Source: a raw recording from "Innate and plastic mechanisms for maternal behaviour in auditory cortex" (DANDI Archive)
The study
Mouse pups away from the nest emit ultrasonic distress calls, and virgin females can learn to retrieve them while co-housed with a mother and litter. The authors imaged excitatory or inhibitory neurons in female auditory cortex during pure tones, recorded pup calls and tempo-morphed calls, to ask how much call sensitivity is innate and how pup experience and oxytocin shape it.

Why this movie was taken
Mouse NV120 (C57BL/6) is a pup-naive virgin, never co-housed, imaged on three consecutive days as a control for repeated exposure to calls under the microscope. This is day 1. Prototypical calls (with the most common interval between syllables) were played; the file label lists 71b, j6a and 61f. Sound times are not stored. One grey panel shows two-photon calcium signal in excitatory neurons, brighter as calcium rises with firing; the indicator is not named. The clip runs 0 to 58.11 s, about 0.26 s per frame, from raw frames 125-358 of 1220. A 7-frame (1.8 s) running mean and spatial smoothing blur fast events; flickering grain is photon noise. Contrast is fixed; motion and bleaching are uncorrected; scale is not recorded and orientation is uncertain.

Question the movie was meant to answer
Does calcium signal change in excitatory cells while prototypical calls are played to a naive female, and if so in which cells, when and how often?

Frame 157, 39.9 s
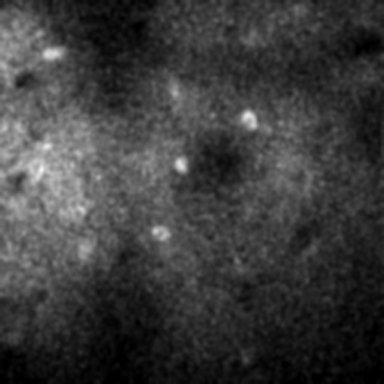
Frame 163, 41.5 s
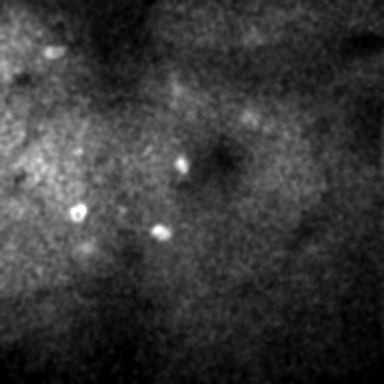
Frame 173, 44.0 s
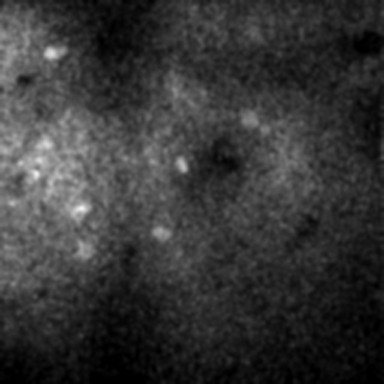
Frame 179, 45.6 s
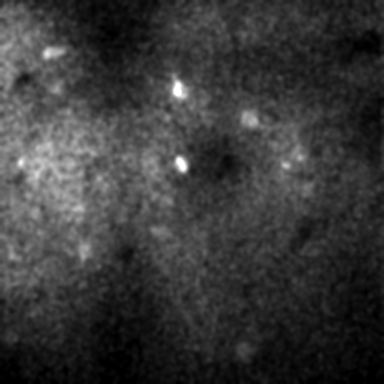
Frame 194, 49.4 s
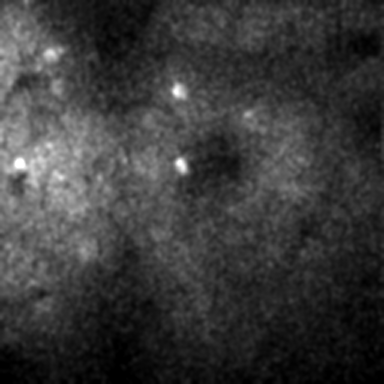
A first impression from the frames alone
One soma joins the regular neuropil rise only on its fourth and fifth repeats. This cell becomes a bright ring near 40 s and is brilliant near 50 to 51 s. Both onsets (about 39.7 and 49.7 s) fall in consecutive neuropil climbs, roughly 1 to 1.7 s after each climb begins. The notes give only faint signal near 10 and 20 s and none near 30 s. It is the clearest candidate for a call-responsive soma. Its late entry could reflect a particular call in the sequence, a change of network state, early facilitation with exposure, or a small depth change. Two events are too few to choose.

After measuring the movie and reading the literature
Cell was already faintly active before brightening
In a mouse that had never cared for pups, one hearing-cortex cell that seemed to join a roughly 10-second rhythm late had in fact risen faintly on two of the three earlier turns, and whether it follows the rhythm or the calls is not settled.

The test that would decide this, alignment to sound times and call order, cannot be run because neither is stored. Whether the cell answers the calls is untested.

What is seen: one excitatory soma in a pup-naive mouse becomes a bright ring at 40-43 s and again, brighter, at 50-52 s, 9 and 10 robust SD above baseline with clipped peaks. Movement is about 0.6 px or less at both. Two steady somata dip near 50-52 s, so depth may have changed a little, but a fivefold local ring that fades over seconds is not explained by that. The cell rises about 0.5-0.8 s after the neuropil.

The word 'only' is wrong. The cell also rose on the cycles near 10 and 20 s, by 80 and 78 units, above the 99th percentile of control patches. Four of five cycles pass that mark; the 30 s cycle does not. The later same-day clip has two of five, day 2 none clearly. A dim in-phase change in the darkest pixels means a small shared brightness component in the weak rises cannot be excluded.

The rhythm is weak within this clip (p=0.12). Pooled over the mouse's three recordings, the neuropil favours 40 raw frames, 10.24 s (p=0.003 or less at that period). For the cell, two clips about 840 raw frames apart jointly favour exactly 40.0, with or without the large events, and the weak part of one predicts the phase of the other at 1 in 40. Against this, the search-corrected tests fail (p=0.125 and 0.19), the later clip alone fails (p=0.43), one neuropil-regressed version prefers 42.0, day 2 is negative, and six other somata are not locked. I put locking at about 60%.

Lasting facilitation is argued against by one clip: a large event at its start, then weak rises and a miss. Call identity and network state stay open.

Could processing produce it? The running mean advances onsets by about 0.8 s and cannot create a 40-frame period. The two large events occur in a 58 s excerpt beginning at raw frame 125; 'fourth and fifth' counts cycles of the excerpt, not of the recording, so 'late entry' is partly a product of where the clip starts.

Variable responses to identical sounds are established. The source paper was not readable. This is one unreliable cell; the full 1220-frame trace is needed.

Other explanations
1) Spontaneous variable firing that falls on the cycle by chance, about 35%: the corrected period tests do not exclude it.
2) Lasting facilitation with exposure, about 5-10%: the later clip has one large event already under way at its start, then rises of 30, 30, 53, 47 and none. One clip, so argued against, not excluded.
3) Call identity as the cause of strong and weak trials: untestable without call order.
4) Shared network state as a contributor, about 40%: several somata are more active after 36 s; another peaks with the target at 41.3 s but not at 51 s.
5) Lateral or depth movement, about 5% as the cause of the large events: displacement about 0.6 px or less at both, correlation with the target -0.02 and -0.23. But two steady somata dip at 50-52 s, so some depth change is likely, and in the later clip the target correlates with shift (0.48, -0.58).
6) Neuropil leakage or a common brightness change, about 10% for the weak rises: the darkest pixels also rise in the same phase (1.3-1.6% in this clip, 1.1% in the later), through scattered light or gain. Ring subtraction and quiet patches argue against it as the whole cause.

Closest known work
Nearest: PMC10956720 (opened): two-photon imaging of awake mouse auditory cortex with sounds every 5 s; single cells respond variably to identical repeats. Same: trial-to-trial variability. Differs: tones, no pup calls. What is left as new here is one cell in one mouse, plus an unproved 40-frame cycle.
PMC2214813 (opened): awake rat, sparse responses, most cells silent much of the time. Differs: electrophysiology.
PMC5830453 (opened): sparse pup-call responses in naive females and mothers. Differs: targeted patch recording, averages over trials.
PMC11538960 (opened): two-photon vocalisation responses, responsiveness judged over 10 repeats following Schiavo et al. 2020. Differs: young mice, adult male calls.
PMC7459331 (opened): strong burst-responding cells after sound training. Differs: training.
PMC8387235 (opened): same laboratory; call responses grow over days of co-housing. Differs: days, not one recording.

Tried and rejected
My first report gave 80% for trial locking from fixed-period tests; the period-corrected tests and the later clip alone do not support that, so it is lowered to about 60%. Within-clip rhythm test: weak. A motion script failed on an unsupported argument and was rerun. Adding day 2 to the target's scan favours 42.0. Absolute-phase agreement with two other mice: none consistent. No repeated frames: smallest frame difference is close to the median. Quiet control patches are an easier null than active cells; the six other active or steady somata (ranks 59-206 at period 40) are the fairer comparison.

